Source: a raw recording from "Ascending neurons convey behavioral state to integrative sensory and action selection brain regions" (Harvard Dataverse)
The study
The authors screened ascending neurons, which project from the fly's ventral nerve cord to the brain, imaging their axons in the neck connective by two-photon microscopy while tethered adult female Drosophila behaved on a spherical treadmill.

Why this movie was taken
It is one of 50 representative videos, one per driver line; different lines label different neurons and are not controls for each other. Top: side camera, fly facing right, scale unknown. Bottom: synchronized cross-section of the connective. SS38631 split-Gal4 drives OpGCaMP6f (cyan, calcium) and tdTomato (red, activity-independent); both bright looks whitish. White outlines and magenta numbers 0 and 1 are burned-in axon ROI marks and can hide part of an axon. About 0.16 µm/pixel horizontally; vertical scale unknown. 30 frames/s, 0 to 9.97 s; the two-photon image updates only about 4.3 times/s. No CO2 puff is recorded. The excerpt is seconds 65-75 of a compressed 150 s video, picked automatically from fluorescence traces. Speckle is noise and can mask small changes; black margins are probably padding or motion correction. This is not dF/F.

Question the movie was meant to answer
Does calcium fluorescence in these axons vary with what the fly is doing, and if so, with which behavior?

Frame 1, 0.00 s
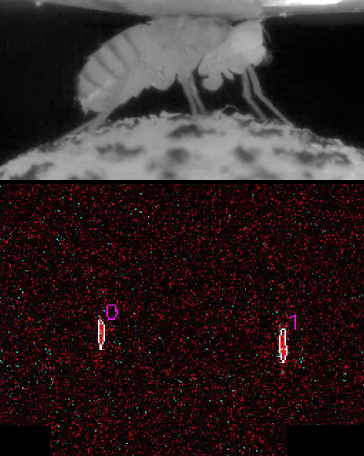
Ascending neurons have cell bodies and dendrites in the ventral nerve cord, where leg motor circuits and proprioceptive inputs lie, and send axons through the neck to the brain. From other work, they can tell the brain what the body is doing, such as walking, resting or grooming. Here SS38631 labels two axon profiles far apart in the connective, probably a left-right pair of the same cell type. When an axon fires, voltage-gated channels admit calcium, which binds OpGCaMP6f and raises its fluorescence within a fraction of a second; the signal then decays more slowly, so it trails spiking and cannot resolve single spikes. TdTomato ignores calcium and shows that the axon is present and in focus. The test is whether OpGCaMP6f rises and falls with particular actions of the tethered fly.

The fly now appears to be standing with its proboscis partly out below the head. Its visible front, middle and hind legs extend to the ball and none is obviously lifted to groom or swing, though one frame cannot exclude slow movement. Both axons carry clear tdTomato with little OpGCaMP6f inside their outlines, so both seem to be at low calcium. That suggests little firing, although weak activity could be hidden by the speckle and the outlines.

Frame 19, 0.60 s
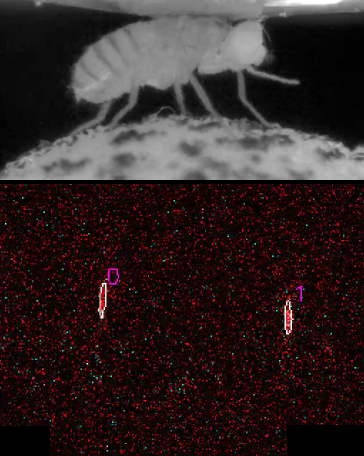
The fly goes from standing to a brief proboscis extension and starts stepping while the proboscis is still out. The proboscis, already partly extended, lengthens until its tip reaches or nearly reaches the ball at about 0.30 s, then folds back under the head by about 0.5 s. Proboscis motor neurons in the brain drive this movement, while leg circuits in the nerve cord drive the stepping. A front leg is off the ball by 0.27 s, a hind leg lifts at 0.30 s, and the middle legs change places by 0.40 s. The ball rolls rearward by roughly 9° between 0.23 and 0.43 s with almost no turning, as in a few straight forward steps. It then almost stops while a front leg moves up and down in the air ahead of the head from 0.43 to 0.60 s. The overlap shows that extension and leg stepping can run together for about 0.2 s.

Neither axon shows a clear OpGCaMP6f rise through this sequence, while both keep their tdTomato. Their position shifts together, probably because the connective moves with the body. So these neurons show no obvious response to brief proboscis extension or to the first steps, although the slow imaging and indicator lag mean a response to stepping could still be emerging.

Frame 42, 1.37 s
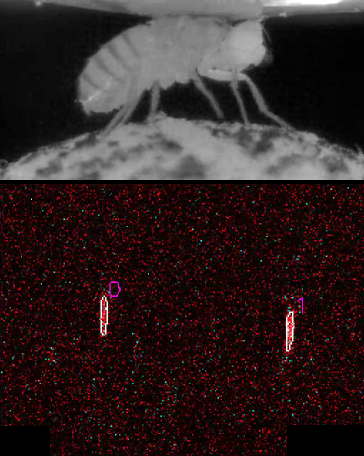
The fly moves from its first steps into sustained walking, and it steers as it goes. The ball first swings slightly with little forward travel, then from about 0.8 s rolls rearward by nearly 30° in all by 1.37 s. Superimposed on this are two turns toward the camera side, about 13° at 0.80-0.97 s and a larger one that begins at about 1.23 s. The front legs are drawn close together with both feet low at 0.73-0.87 s. Forward reaches then follow in quick succession, at 0.90, 1.00, 1.10 and 1.30 s, with returns to the ball between them. That sequence fits repeated swing and stance better than grooming. Leg motor circuits in the nerve cord are probably alternating these phases, with unequal strides on the two sides producing the turns and leg proprioceptors reporting each movement back.

Both axons keep their tdTomato, yet neither shows a clear OpGCaMP6f rise. They shift together within the connective, as expected from tissue movement. About half a second of brisk walking should be long enough for strong firing to become visible, so indicator lag is now a weaker explanation. These neurons probably do not fire strongly at walking onset, but weak or delayed activity remains possible.

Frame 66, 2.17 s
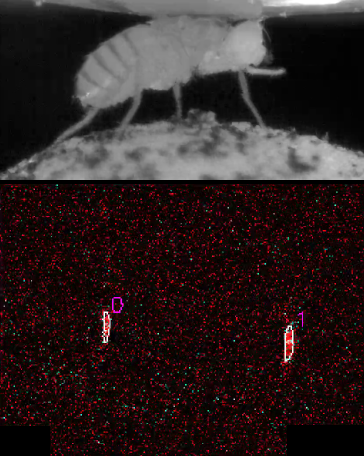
The fly keeps walking forward while turning one way and then the other. The ball rolls rearward by about 30° through this interval, fastest around 1.75-1.9 s and more slowly afterwards. At 1.50-1.83 s it also rotates by about 35-45° in the sense of a turn away from the camera side, and by 2.1 s that has reversed. The legs alternate: a middle leg is off the ball at 1.90 s and again at 2.00 s, and down between. Front-leg reaches at 1.70 and 1.90 s are followed by both front feet on or near the ball at 1.93-1.97 s, then by another reach at head height at 2.00-2.03 s and one straight ahead at 2.17 s. These are successive swings with stance between them, so leg circuits are stepping rhythmically while left-right differences in drive probably steer the fly.

Neither axon shows sustained OpGCaMP6f brightening. Axon 1 carries more OpGCaMP6f in the single image taken at 1.73 s, but is back to its low level in the next one, so noise, focus or one brief burst could explain it. With more than a second of walking and a turn in each direction now covered, a strong, sustained walking or turning response looks unlikely; small or step-locked changes could still escape the slow, noisy imaging.

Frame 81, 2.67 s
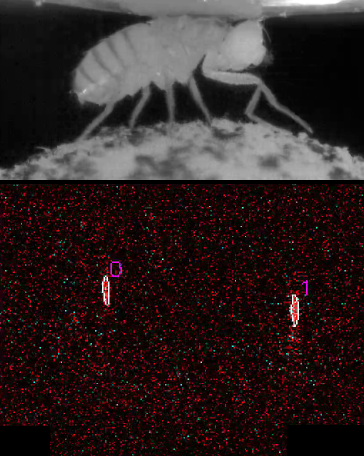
The fly keeps stepping but now travels mostly in turns, its front legs cycling between swing and stance. The ball rolls rearward by only about 12° here, less than half the earlier rate. It meanwhile completes a turn of about 40° toward the camera side by 2.30 s, then rotates back by 15-20° by 2.57 s, and a further reversal of about 20° is under way at 2.67 s. A front leg is out ahead at 2.17-2.20 s, both are down by 2.27 s, and further reaches at 2.30-2.40 s and at 2.60-2.63 s are each followed by a return to the ball. Leg circuits are therefore still running a swing-stance rhythm, with the side-to-side balance of stance forces probably changing from one group of steps to the next.

Neither axon shows a clear OpGCaMP6f rise, while both keep their tdTomato, and both shift together by 2.67 s, probably as the connective moves. Strong drive from continued stepping or turning looks still less likely. Only three new calcium images cover these swings, so weak step-locked activity remains untested.

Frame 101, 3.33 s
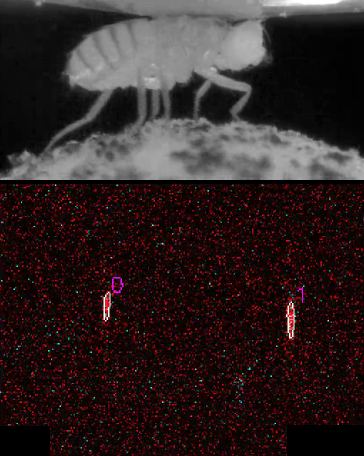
The fly breaks off forward walking and shifts and turns on the spot while its legs keep moving, so leg motor activity is now partly uncoupled from forward travel. The ball rotates about 17° toward the camera side with a little forward roll at 2.70-2.97 s, is nearly still until about 3.20 s, then swings rapidly by a further 26° toward the camera side by 3.33 s. Both front feet are drawn together under the head at 2.80-2.93 s. From 2.97 to 3.23 s one front leg moves up and down in the air, beside the head at 3.10 and 3.20 s and low in front at 3.17 s, while its partner stays planted. A middle leg lifts at 3.13 s, and a hind leg trails off the ball at 3.00 and 3.27 s. With the ball almost still, the waving front leg is probably searching for footing or preparing the turn that follows; a brief touch to the head is possible, but no sustained grooming appears.

Both axons keep their tdTomato without a clear OpGCaMP6f rise. They shift and tilt together, probably because posture changes move the connective. High front-leg movements therefore evoke no obvious strong response here, although only two new calcium images, at 2.90 and 3.13 s, cover them, and the fast turn has hardly been sampled.

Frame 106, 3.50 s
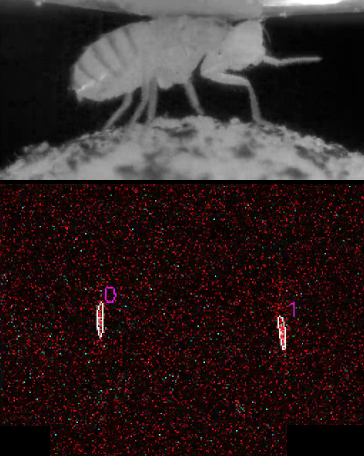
The fly reverses its turn rather than resuming straight walking. The ball's near face swings rearward by about 22° in 0.17 s in the sense of a turn away from the camera side, with essentially no forward roll, undoing most of the turn just made. Legs step quickly to do this: a front leg passes head height at 3.37 s and is beside its partner by 3.40 s, another reach goes from low in front at 3.43 s to high at 3.47 s and is still out at 3.50 s, and the trailing hind leg is replaced by hind legs placed farther forward under the abdomen. Leg circuits on the two sides are probably producing unequal or opposed stance forces while keeping the swing-stance rhythm. The high reach accompanies turning as well as straight walking, so it looks like this fly's usual front-leg swing.

Only one new calcium image arrives, at 3.37 s, and it stays on screen through 3.50 s. In it both axons, displaced together, keep their tdTomato without a clear OpGCaMP6f rise. The neurons therefore still look quiet just after the fast turn toward the camera side, but their response to this reversal has not yet been sampled.

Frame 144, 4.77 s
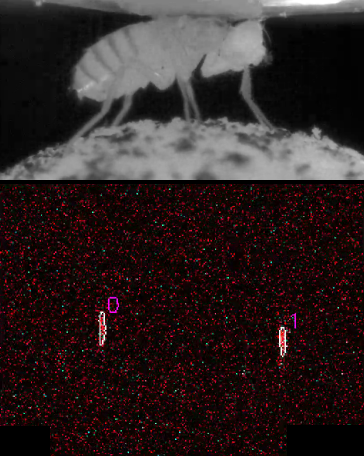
The fly takes its last forward steps and settles into quiet standing. The ball rolls rearward by about 8° until 3.73 s and then stays put. Front-leg swings at 3.60-3.63 s and 3.73-3.83 s outlast most of this travel; a middle leg steps up beside its partner by 3.77 s, and the last front leg lands by about 3.87 s, probably final steps that rebalance support. From then to 4.77 s the visible legs keep nearly the same stance. Leg circuits have probably swapped rhythmic swing and stance for steady postural drive, with load and joint-position sensors still active.

Axon 1 now begins to behave differently from axon 0. Its OpGCaMP6f is moderately higher than during walking, most clearly in the three images from 4.07 to 4.53 s, and falls back at 4.77 s, while its tdTomato stays similar. Axon 0 keeps its low level throughout. A weak calcium rise in axon 1 as the fly comes to rest is therefore possible. Focus is the main alternative, since axon 1's brightness in the two channels tends to vary together. A strong response to stopping remains unlikely.

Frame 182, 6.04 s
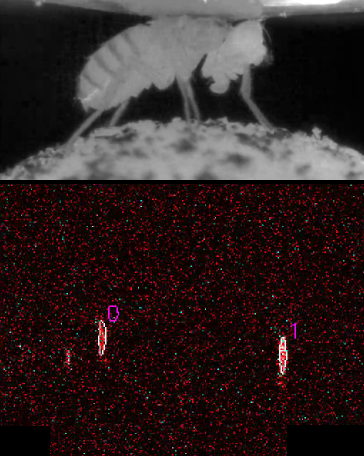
The fly extends its proboscis again, this time while standing still. All visible legs keep their stance and the ball does not turn, so leg circuits probably continue steady postural drive. The proboscis is folded at 5.20 s, starts to emerge by about 5.3 s, is longest around 5.6-5.7 s and stays partly extended to 6.04 s without reaching the ball. Brain motor neurons are probably sustaining it. The abdomen's tip also draws slightly forward, which suggests abdominal muscle contraction.

Axon 1's OpGCaMP6f climbs over this period, and in the images from 5.47 to 5.94 s it is nearly half again as high as during walking. Axon 0 stays at its low level, and axon 1's tdTomato rises only slightly. This looks like a modest calcium rise in one axon. It was already a little raised at 5.00 s, before the proboscis moved, so rest or posture could drive it as well as extension; some focus change is also possible. A faint unoutlined profile beside axon 0 appears in the images from 5.24, 5.70 and 5.94 s but not 5.47 s. It carries both fluorophores and keeps a fixed distance from axon 0, so it is probably another labelled process moving through focus.

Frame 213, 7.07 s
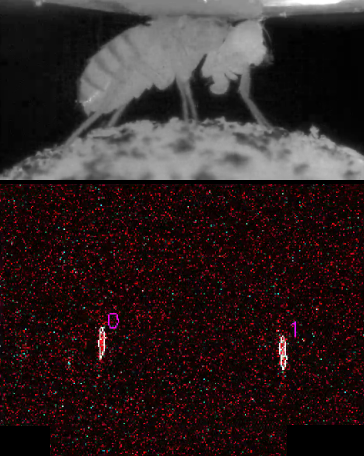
The fly keeps standing with its proboscis partly out, so brain motor neurons are probably sustaining the extension while leg circuits hold posture. The proboscis neither reaches the ball nor fully folds away. A small process in front of its tip, probably a maxillary palp or another mouthpart, stands out more clearly later on, probably because the proboscis angle changes slightly. The feet stay planted and the ball does not turn.

Axon 1's OpGCaMP6f stays raised throughout: it is highest at about 6.40 s, when it is nearly twice its walking level, and is only slightly lower at 6.63 and 6.87 s. Axon 0 shows no comparable run of raised images, so the change is one-sided. Axon 1's tdTomato, although partly saturated, changes little, which favours a real calcium rise over focus alone. With slow imaging and one episode, this could reflect continued proboscis extension, prolonged rest, an abdominal or neck posture, or another input not visible from the side. The faint neighbour of axon 0 fades by 6.40 s and returns weakly, as expected of a process near the focal plane.

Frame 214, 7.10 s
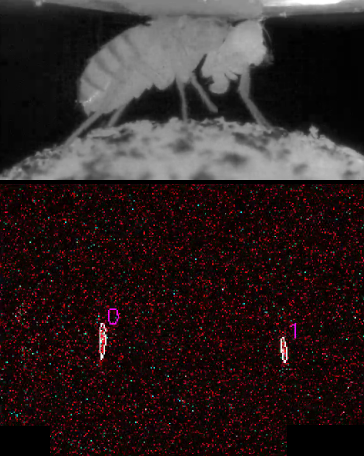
The fly ends its quiet stance by lifting one middle leg. Within a single video frame the leg leaves its place beside its partner and angles forward, with its foot clear of the ball below the still-extended proboscis. The other visible legs stay planted and the ball does not turn, so body support has probably shifted onto them while flexor and forward-swing motor neurons drive this one leg. It could be the start of walking, a single postural step, or a reach toward the front legs or mouthparts; one frame cannot say which, and no contact is visible.

A new calcium image arrives with the lift. Axon 1's OpGCaMP6f has dropped clearly from its raised level in the preceding images, although the proboscis is still out, so its rise did not last as long as the extension. Its tdTomato is also somewhat weaker and its profile shorter, so tissue movement may contribute to the drop. Axon 0 is unchanged. Because each image takes about 0.23 s and the indicator lags, calcium was probably already falling before the leg moved, and the response to the leg lift remains untested.

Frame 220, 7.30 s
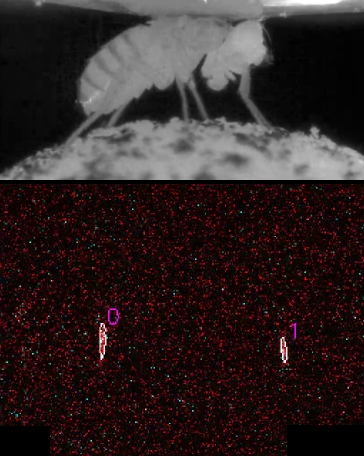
The fly completes a single middle-leg step and returns to standing. The raised foot is back on the ball by 7.14 s, one video frame later, planted a little ahead of its partner, and it stays there through 7.30 s. Other work puts a fly's swing phase at a few tens of milliseconds, so this fits one ordinary swing followed by stance. No other visible leg steps and the ball does not turn, which favours a postural adjustment over the start of walking or a reach toward the mouthparts. Local circuits for that leg probably ran one swing without engaging the alternating rhythm, and load sensors in the leg should now report renewed support. The proboscis stays partly extended throughout.

The axons cannot yet be judged: the calcium image that arrived with the lift stays on screen unchanged through 7.30 s, so it says nothing new about OpGCaMP6f after the step.

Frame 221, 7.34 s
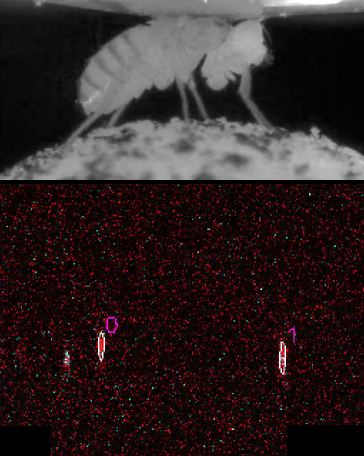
The fly holds its stance after the isolated middle-leg step, with the proboscis still partly out and the ball still, so its leg circuits have probably returned to steady postural drive. The first new calcium image since the lift arrives now and probably covers the time around and just after touchdown. Both axons keep their tdTomato without an OpGCaMP6f rise, so one step and the renewed load on that leg evoke no obvious strong response. A weak or late one would need the next images. Axon 1 is back at its low walking level even though the fly still stands with its proboscis out, so neither standing nor proboscis extension is enough by itself to keep it raised.

The unoutlined process beside axon 0 reappears at the same distance from it as before. Its OpGCaMP6f relative to its tdTomato is now roughly one and a half times that at 5.24-5.94 s. Its return suggests that a similar focal plane is again being imaged, which makes focus a weaker explanation for axon 1's earlier rise. A calcium rise in this process is possible, but one noisy image cannot link it to the step, and autofluorescence is also possible.

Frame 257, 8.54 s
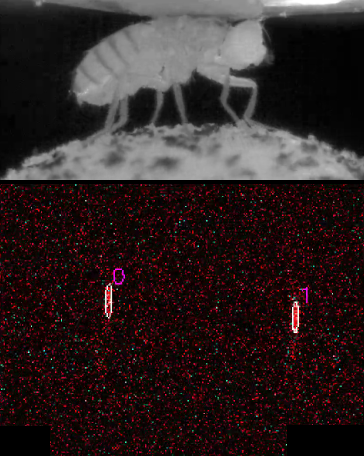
The fly ends its long stance and starts walking forward again. It holds posture with the proboscis partly out until a middle leg lifts at 8.14 s, followed by a hind leg at 8.17 s. This time other legs join: a front leg is straight out at 8.24-8.27 s and again at 8.37-8.40 s, and both hind legs are well forward by 8.54 s. The ball rolls rearward by about 12° from 8.14 s with very little turning. The proboscis is still partly out at 8.24 s and folded by about 8.30 s, so it retracts after stepping has begun. Leg circuits have probably recruited alternating stepping as proboscis drive ended; the abdomen also straightens and rises.

Both axons keep their tdTomato, and OpGCaMP6f stays low in both. Stance images after 7.34 s make a delayed response to the isolated step unlikely, but indicator lag leaves this second walking onset only partly sampled. The axons shift far together as walking begins, as expected when body movement displaces the connective.

The process beside axon 0 keeps a high OpGCaMP6f-to-tdTomato ratio at 7.57 s, loses about half of it at 7.80 s with tdTomato still clear, and nearly disappears in both channels by 8.04 s. The first change could be falling calcium in that process; the second is better explained by loss of focus.

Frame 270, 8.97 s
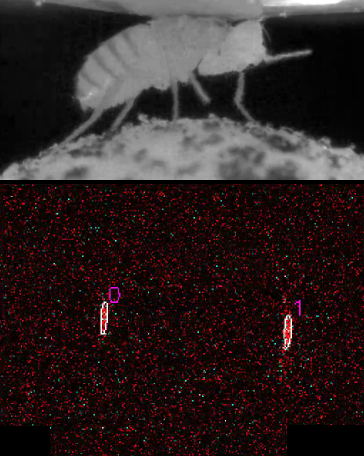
The fly's second walking bout starts haltingly, then becomes brisk. The ball hardly moves from 8.57 to 8.73 s while both front feet stay down, and a hind leg trails at 8.70 s and comes forward by 8.74 s. A front leg then reaches ahead at 8.77 s and to head height at 8.80 s, and the ball rolls rearward about 12° by 8.97 s with no clear turn. Both front legs are at or near the ball at 8.90 s; by 8.97 s one is straight out at head height and a middle leg is also in the air. Leg circuits have probably moved from a few hesitant steps to full alternating swing and stance, with the high front-leg reach seen in the first bout.

Two new calcium images show both axons shifting together, keeping tdTomato and lacking a clear OpGCaMP6f rise. Having sampled this restart, they make a strong response to walking onset unlikely; the brisk phase is barely covered given indicator lag. A tiny OpGCaMP6f spot between the axons appears only in the 8.74 s image, so it could be noise or a process crossing focus.

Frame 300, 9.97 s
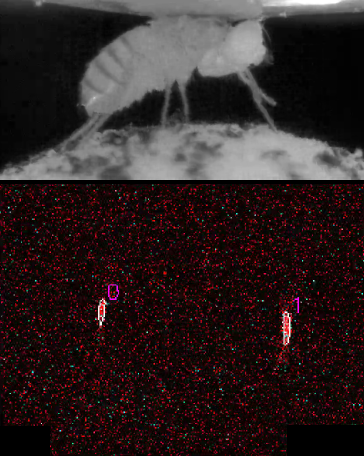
The fly walks forward briskly, hesitates in a turn, and is moving forward again at the end. The ball rolls rearward by about 40° from 8.97 to 9.53 s, the fastest walking in the clip. It then stops rolling for about a quarter of a second while rotating about 15° in the sense of a turn away from the camera side, and from 9.77 s rolls forward again with a larger turn, nearly 30°, toward the camera side. Front-leg reaches and middle-leg swings recur through the bout, and the hind legs go from under the abdomen at 9.80 s to trailing behind by 9.97 s, as in stance. Leg circuits probably keep alternating swing and stance, with left-right differences producing the turns.

Four new calcium images cover this. Both axons shift together and keep their tdTomato. Axon 0 stays low; axon 1 is moderately higher at 9.44 and 9.67 s and lower again at 9.90 s, too short and weak to tie to the brisk walking or the turn. Across the clip, axon 1's clearest rise came while the fly stood with its proboscis out, at about 5.5-6.9 s, not during walking. A single one-sided episode that faded while the proboscis was still out cannot show what drives these neurons; other actions, such as sustained grooming, are not seen here.

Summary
Ascending neurons carry signals from the ventral nerve cord to the brain. Firing admits calcium that brightens OpGCaMP6f, while tdTomato shows whether the axon is present and in focus. Here SS38631 labels two outlined axons, probably a left-right pair.

The fly stands at 0.00 s with its proboscis partly out, lengthens it briefly (longest at about 0.30 s), and starts stepping while it is still out. It walks with high front-leg swings until about 3.73 s, and from about 0.8 s it steers repeatedly, with turns of up to about 40° to each side. Forward travel slows after about 2 s and turning dominates from 2.6 to 3.5 s. By about 3.87 s it stands. The proboscis emerges at about 5.3 s and stays partly out until about 8.3 s; one middle leg steps alone at 7.10-7.14 s. Walking restarts at 8.14 s, is fastest at 8.97-9.53 s, hesitates in a turn, and continues to 9.97 s.

Leg circuits thus probably alternated between rhythmic stepping and postural drive. Both axons kept their tdTomato and shifted together, as a moving connective would make them. Axon 0 stayed at low OpGCaMP6f. Axon 1 rose modestly while the fly stood, most clearly at 5.5-6.9 s.

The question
The movie answers this only partly. Neither axon shows a clear, sustained OpGCaMP6f rise with walking or turning, or after an isolated step (7.34 s). Axon 1's OpGCaMP6f is about half again higher, on average, at 5.24-6.87 s than during movement. It peaks at about 6.40 s, while the fly stands with its proboscis out, and returns to its low level by 7.10-7.34 s. Axon 0 does not change and axon 1's tdTomato rises only slightly, so a real one-sided calcium rise is more likely than focus alone. Focus cannot be ruled out, because tdTomato is partly saturated and the two channels covary somewhat in axon 1. The rise may have begun before the proboscis moved and it ended before the proboscis folded, so the best reading is a weak association with rest, possibly with proboscis extension, seen once. No clear rise follows the brief extension at the start. Weak or step-locked responses could be hidden by noise, slow imaging and outlines, and sustained grooming never appears.

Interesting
1. Axon 1 rises for about 1.5 s during quiet standing with the proboscis out, while axon 0 does not. A one-sided ascending signal could report an asymmetric posture or load, or the two profiles may not be equivalent cells. Confidence is low to moderate, from one episode. Image many standing bouts with and without proboscis extension, with unsaturated tdTomato for ratios and cameras on both sides.

2. Stepping starts before the proboscis is fully folded: at 0.27 s, with folding by about 0.5 s, and at 8.14 s, with folding by about 8.3 s. Walking may suppress extension after it begins, rather than the two being strictly exclusive. Confidence is low to moderate, with only two transitions. Score many bouts, then activate proboscis motor neurons optogenetically during walking.

3. One middle leg steps alone at 7.10-7.14 s, whereas a similar lift at 8.14 s precedes walking. Local leg circuits may run one swing without recruiting the other legs. The isolated step is fairly certain, its cause a guess. Track all six legs, including the far side, and silence leg load sensors to see whether such steps change.

4. An unoutlined process beside axon 0 appears intermittently from 5.24 s at a fixed distance from it. Its OpGCaMP6f relative to tdTomato is higher at 7.34-7.57 s than before, and lower again at 7.80 s. It could be another labelled neuron or a branch with its own calcium changes, but it is close to the focal limit and noisy. Volumetric imaging with a tdTomato-normalised ratio, plus single-cell labelling, would test this.

